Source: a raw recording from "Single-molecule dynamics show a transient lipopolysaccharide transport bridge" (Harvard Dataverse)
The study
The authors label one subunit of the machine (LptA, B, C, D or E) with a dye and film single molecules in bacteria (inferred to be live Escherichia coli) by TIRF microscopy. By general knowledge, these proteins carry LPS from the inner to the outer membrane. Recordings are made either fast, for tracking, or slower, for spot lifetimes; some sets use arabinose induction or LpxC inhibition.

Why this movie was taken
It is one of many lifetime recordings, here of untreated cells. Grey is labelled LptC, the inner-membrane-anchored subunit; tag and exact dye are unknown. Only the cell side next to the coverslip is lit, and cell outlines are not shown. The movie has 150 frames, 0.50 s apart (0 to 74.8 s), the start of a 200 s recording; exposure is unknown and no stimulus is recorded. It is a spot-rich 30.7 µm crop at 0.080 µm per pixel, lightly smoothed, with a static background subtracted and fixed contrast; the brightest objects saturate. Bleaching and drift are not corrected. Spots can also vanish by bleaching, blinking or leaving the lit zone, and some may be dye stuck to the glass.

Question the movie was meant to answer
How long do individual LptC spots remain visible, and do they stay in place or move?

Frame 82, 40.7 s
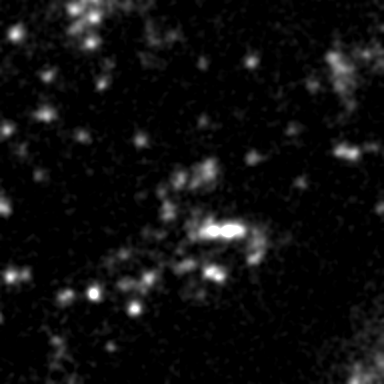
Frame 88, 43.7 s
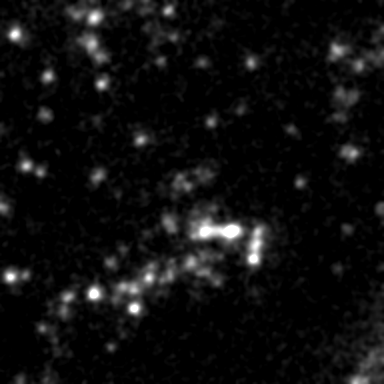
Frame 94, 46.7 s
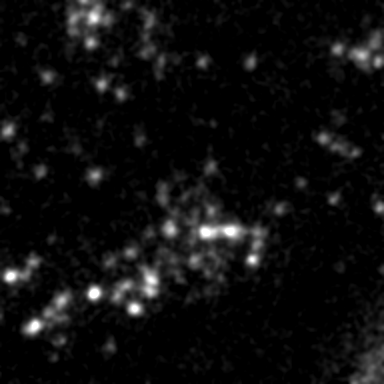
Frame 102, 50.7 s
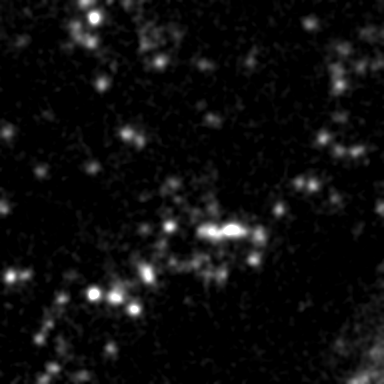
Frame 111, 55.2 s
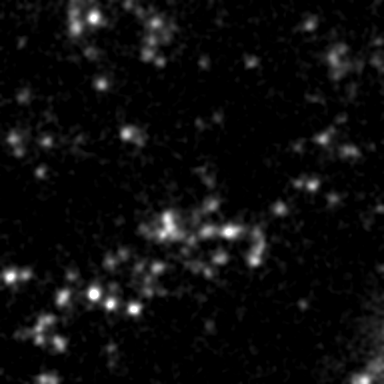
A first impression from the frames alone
A class of dim, isolated, very long-lived LptC spots accumulates in the second half. The upper-middle and right areas hold few isolated spots in the first 20 s but many faint, similar, unmoving ones by 58-70 s. Examples are a spot below the upper-left patch (from about 38 s to the last frame), one in the upper middle (39.7 to about 72 s), one farther right near the top (about 50 to 73 s), and one below the upper-right patch (44.2 to about 68 s). They rarely leave, unlike brighter spots in the cells. The summary says the total number of compact spots hardly changes, so the population may be shifting from cell-associated to isolated long-lived spots. The likeliest cause is dye or shed protein collecting on the glass, which would supply much of the long tail of lifetimes. A less likely cause is slow recovery of dark dyes on LptC held in poorly lit cells.

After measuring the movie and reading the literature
Fixed dim spots light up between bacteria
In this recording small fixed spots between the glowing bacteria roughly double in number, but only one of five sister recordings rises similarly; they outlast the average spot in cells, though not the equally still ones, and are most likely stray or flickering dye on the glass.

The tests that would settle this, cell outlines in brightfield and a dye-only or untagged field, cannot be run here. What can be measured is this.

In the main movie fixed spots between the bright cells do increase, from 5.7 to 10.7 per frame, or 7.6 to 16-19 with a mask that does not hide fixed spots. Four of five named spots switch on from near-zero background and stay put; the fifth is in or beside cell haze. The rise survives a doubled threshold.

I first found no lifetime difference, but that mask had swallowed long-lived fixed spots. Corrected, spots outside cells do last longer than tracks inside: 37% against 16% survive 20 s, departure hazard ratio 0.62 (0.44-0.89). They provide 17 of 40 tracks of 20 s or more, and 53 of 134 in the five 0.5 s movies. So the reader was right that they could supply much of the long tail. Late arrivals also outlast early ones here (0.40, 0.20-0.82). But compared with equally still spots inside cells the difference is not resolved (main 0.72, 0.42-1.24; pooled 0.92, 0.67-1.26), so stillness may explain it. They do leave: 25 between 37.5 and 73 s. They are not dimmer in this movie, though they are in 4 of 5 others. The in-cell count hardly falls, so nothing shows a shift between pools.

The rise is not general. Of five sister movies, one rises weakly; the rest peak and fall, stay level or decline. Onsets over six movies are 66 then 66. The main movie's p = 0.008 is uncorrected, and this crop was chosen for the rise. The longer lifetime has the same direction in four of five sisters, significant in one, and is reversed in the LptB movie.

The best explanation, about 0.75, is dye or labelled debris fixed to glass, landing or re-lighting. In main, 24 of 34 testable onsets come from under 15% of the on-level, and jitter is lower outside cells in 6 of 6 movies, also at matched brightness. Against it, 10 of 34 had prior signal, and re-lighting after a clear dark gap was seen in only 4 of 16 same-site pairs, plus one site seen by trace (x47 y75). LptC in faint cells, about 0.20, stays open, since faint rods lie in the gaps.

The source paper could not be opened. Adhering particles outside E. coli and TMR blinking are already described in PMC6372142. What remains is a practical caution for this dataset: without cell outlines, roughly four in ten long tracks in these crops lie outside the cell mask.

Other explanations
(a) LptC in dim or poorly labelled cells, about 0.20. FOR: faint rods exist in the gaps; the upper-middle spot is in or beside haze; clustering within 40 px in main (37 pairs against 25.9, p = 0.04) and within 25 px in other4 (p = 0.024); hazard equal to still in-cell spots also fits bound LptC. AGAINST: no excess at 12 or 25 px in main or at other scales elsewhere (24 tests uncorrected); most onsets start from near-dark. 
(b) Detection artefact from falling background or focus, about 0.05. AGAINST: rise holds at threshold 18, traces step up, sharpness is nearly flat, and the background also falls in movies without a rise. 
(c) Transfer of LptC from cells to outside, below 0.03. AGAINST: in-cell count hardly falls. 
(d) Landing versus dark-state recovery inside the preferred explanation: undecided; a few sites re-light, most do not within the excerpt.

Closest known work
PMC6372142 (opened at the relevant passages), Halo-TMR in live bacteria, is nearest: fluorescent particles adhere to the coverslip, localisations outside cells are counted per area against washing, residual particles are the likely cause of a small immobile fraction, and TMR photoswitches repeatedly. Same: fixed emitters outside E. coli, adhesion and blinking. Differs: protein, probably dye and illumination. Left as new: only the numbers for this dataset, namely the time course in one movie and the share of long tracks outside cells. 
PMC6536506 (passages opened): HaloTag counting in E. coli with wash and untagged controls. 
PMC12684252 (passages opened): dye retention inside E. coli. 
PMC5621771 (passages opened): labelling protocol. 
PMC10842706 (source): could not be opened.

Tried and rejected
The first mask swallowed three of five named spots; from it I concluded equal lifetimes (z -0.8) and 9 of 42 long tracks. Both are withdrawn: the corrected mask gives HR 0.62 and 17 of 40. The corrected mask has its own bias: it excises fixed spots, so a still spot at a cell edge may be counted as outside. In-cell tracks are also shortened by motion and lengthened by chaining of neighbours. Same-site pairs as proof of blinking: mostly rejected (4 of 16 with dark gaps). Clustering as a test for hidden cells: inconclusive. Excerpting: the clip is a spot-rich crop and the first 75 of 200 s, so the rise may be particular to this crop or window, and tracks alive at the end are censored. Smoothing, fixed contrast and saturation cannot create steps from zero at fixed sites, but clip bright amplitudes; 5-frame median filtering favours still spots and hides short ones. Static background subtraction cannot create a rise by itself.

